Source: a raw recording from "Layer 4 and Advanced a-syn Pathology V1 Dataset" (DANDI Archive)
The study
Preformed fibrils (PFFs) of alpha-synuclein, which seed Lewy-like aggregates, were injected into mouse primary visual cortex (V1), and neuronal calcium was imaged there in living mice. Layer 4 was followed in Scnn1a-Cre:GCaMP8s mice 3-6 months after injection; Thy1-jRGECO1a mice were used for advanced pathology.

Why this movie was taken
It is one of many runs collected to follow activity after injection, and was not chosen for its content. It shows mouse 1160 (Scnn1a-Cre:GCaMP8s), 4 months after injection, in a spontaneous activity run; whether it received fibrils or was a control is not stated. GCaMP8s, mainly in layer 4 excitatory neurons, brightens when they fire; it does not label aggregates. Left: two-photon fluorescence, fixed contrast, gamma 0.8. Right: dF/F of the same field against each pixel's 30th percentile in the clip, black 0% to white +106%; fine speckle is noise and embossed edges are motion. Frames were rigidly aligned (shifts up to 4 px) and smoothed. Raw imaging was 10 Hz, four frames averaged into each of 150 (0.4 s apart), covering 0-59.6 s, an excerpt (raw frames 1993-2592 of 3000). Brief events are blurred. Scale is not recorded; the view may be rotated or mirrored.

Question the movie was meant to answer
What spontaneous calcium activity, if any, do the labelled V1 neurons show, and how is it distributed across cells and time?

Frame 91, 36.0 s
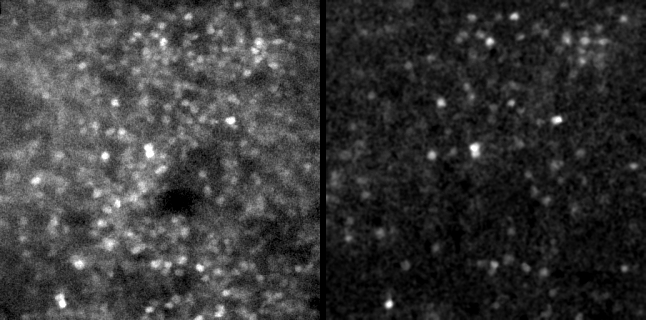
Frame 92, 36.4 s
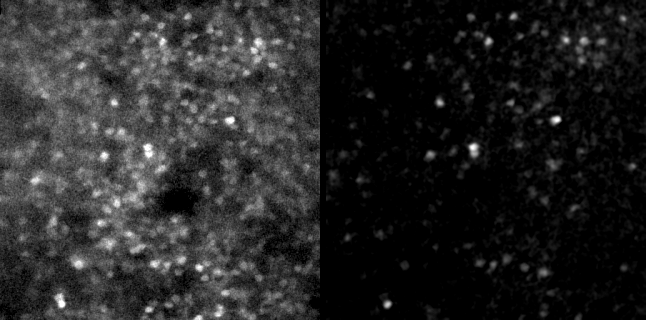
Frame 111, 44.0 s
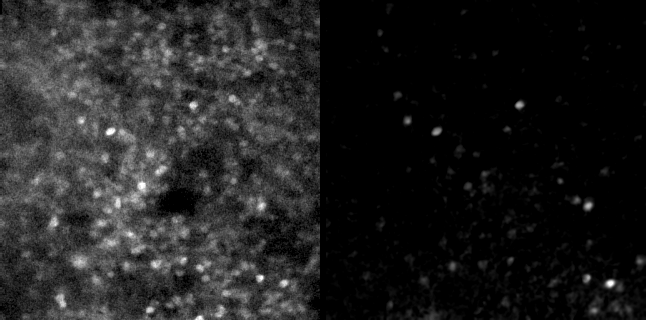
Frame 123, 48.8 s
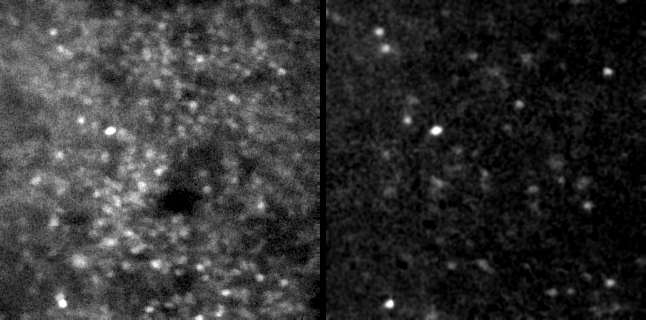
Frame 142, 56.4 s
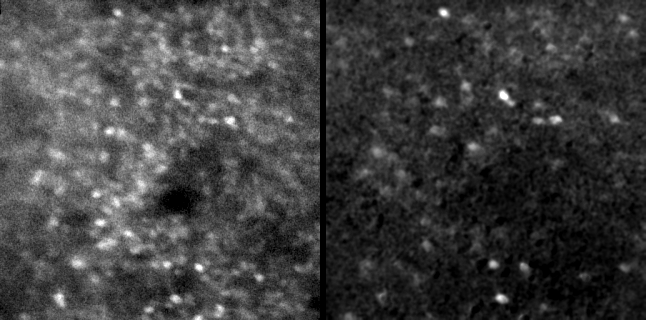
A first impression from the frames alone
A distinct cell set dominates after movement, during the longest neuropil low, before some earlier cells return. Seen: the previously dominant touching pair and upper-right soma fade around 38-40 s. A different small set is prominent at 42.4-45.6 s while the surround is dark. The corner and right-side cells weaken as neuropil recovers by 48.8 s, and former cells return by about 52.8-54 s. Inference: this looks like a switch between network states, with a subset able to fire or preferring to fire when shared activity is low. An axial shift could also replace the visible set and later reverse. The cells at the 20.8-22.4 and 59.6 s lows are largely different, so one fixed low-state ensemble is not supported.

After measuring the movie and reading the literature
Active neuron groups swap as background dims
In one minute from a mouse's visual cortex, 25 of 333 marked spots, mostly nerve cells, faded within a few seconds while 14 others brightened during a dim spell, and 11 of the 25 later came back, though a slight shift of the tissue may have added to the change.

The deciding test, recorded depth together with pupil or running, cannot be run, and the nearest substitute went against a clean neural reading. When neuropil and three components of the tissue image are removed from this movie, only 2 of 14 rising and 1 of 25 falling cells keep their change. A tissue component measured away from active cells turns at about 38-39 s and returns by 50 s. Some tissue displacement probably accompanied the swap, although a regression with five slow terms would also remove true slow activity.

The observation itself holds. Of 333 regions, 25 dim and 14 brighten between 28-37 s and 41.6-47.2 s, while neuropil is low; 11 of the 25 are back above half by 52-57 s. It is in raw somatic fluorescence. As the first reader noted, the late set is silent in the other three lows. 'After movement' is weak, since the blur at 37.6 s is slight, and bigger turnovers occur at 10 and 17 s.

Displacement alone is not the better account. When inactive, 38 of 39 of these cells still stand out from their surround. Away from them the image changes no more than between other epochs, and 46 stable bright cells vary no more than usual. Above all, in a second run of the same field 18 of 20 matched early cells still fluctuate together after neuropil and tissue components are removed (r 0.264, null limit 0.033). The 11 matched late cells do not (r 0.005), and 14 risers is a chance number. So the early cells form a recurring group, but a subset dedicated to low shared activity is not supported.

I withdraw two claims: offsets are not reliably tighter than onsets (p=0.22), and the early cells do not reliably lead the neuropil drop (11 of 25). Clustered turnover beats chance in five of six movies, four of six after tissue components are removed, so turnover of this sort is common here. Cause, mechanism and any fibril effect are untested; injection status is not given.

No source paper was found. The nearest paper I opened, PMC6458908, reports opposed slow populations tied to arousal; PMC8376248 reports stable and transient spontaneous ensembles. What is left is one layer 4 example. Averaging of four frames cannot create a swap lasting seconds, but rigid alignment leaves axial motion and a 60 s excerpt can make one slow fluctuation look like a switch. The full 300 s runs with depth and pupil would settle it.

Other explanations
1. Axial or uncorrected sub-pixel shift as main cause (25%). For: the tissue component and the regression above; stable-cell changes partly reverse (r -0.60, though about -0.5 is expected by chance). 28 of 113 LOW and 73 of 195 EARLY neighbour comparisons change by 0.1 or more. Against: somata visible off-epoch, no larger change far away, and recurrence of EARLY in the other run.
2. Independent slow cells changing by chance (10%). For: 14 rises are a chance number (p=0.51), LOW does not recur, epoch chosen after viewing. Against: EARLY number, timing and recurrence.
3. Movement-triggered switch (4%). The mean decline begins by 36.4 s, before the weak blur at 37.6 s; but only 1 of 25 half-falls precedes 37.6 s, so order is not firm.
4. Darker surround unmasking bright cells (1%). Against: raw F of the main LOW cells rises 0.6-1.2 F0.
5. Fibril-induced persistence: not testable; injection status not given.

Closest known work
Nearest: PMC6458908 (passages opened): frontal units have slow rate changes in two opposite phase groups tied to pupil, and it cites the same in V1. Same: opposed groups over tens of seconds. Differs: electrophysiology, frontal cortex; here layer 4 imaging without pupil.
PMC8376248 (opened): spontaneous V1 L2/3 ensembles, some stable and some transient. Same: one group recurs, another not. Differs: layer, no state link.
PMC9512619 (opened): V1 cells, Scnn1a included, are active, phasic, depressed or neutral after fidgets. Differs: time-locked to behaviour.
PMC5955878 (opened): most V1 cells and neuropil fall in stargazer seizures, a minority rise, membership varies. Differs: seizures, none shown here.
PMC5030095 (opened): layer 4 locomotion responses depend on context; no turnover in passages read.
PMC8643497 (opened): fibril mice show raised S1 L2/3 activity; no switching in passages read.
Left as new: only this example in Scnn1a layer 4 cells, with a group that recurs in a second run.

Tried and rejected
- My earlier idea that offset is shared and onset staggered: rejected (IQR 0.8 v 1.2 s, p=0.22; offsets tighter in 9 of 11 overlapping windows here but 2 of 4 and 1 of 2 in the two other movies that could be scored).
- My earlier idea that the offset leads the neuropil drop by 2 s: rejected; only 11 of 25 half-falls precede 38.8 s.
- Steady neighbours: only partly true, 85 of 113 and 122 of 195 comparisons within 0.1.
- Neuropil subtraction as cause: raw traces show the swap.
- Gross lateral motion: residual shifts at most 0.5 px, frames re-registered; smaller shifts remain.
- Light leak: vessel gap is clipped at the display floor, cannot decide.
- Neuropil sensitivity as a stable cell trait: weak (rho 0.17). Pairwise structure across runs: real but small (r 0.059, null maximum 0.025).
- Main-movie neuropil correlation (EARLY +0.22, LOW -0.27) is partly circular.
- Processing: four-frame averaging limits timing to 0.4 s and cannot make a swap lasting seconds; percentile dF/F does not explain raw changes; display clipping flattens plateaus and may delay half-falls; rigid alignment leaves axial motion; a 60 s excerpt of 300 s may make one slow fluctuation look like a switch.

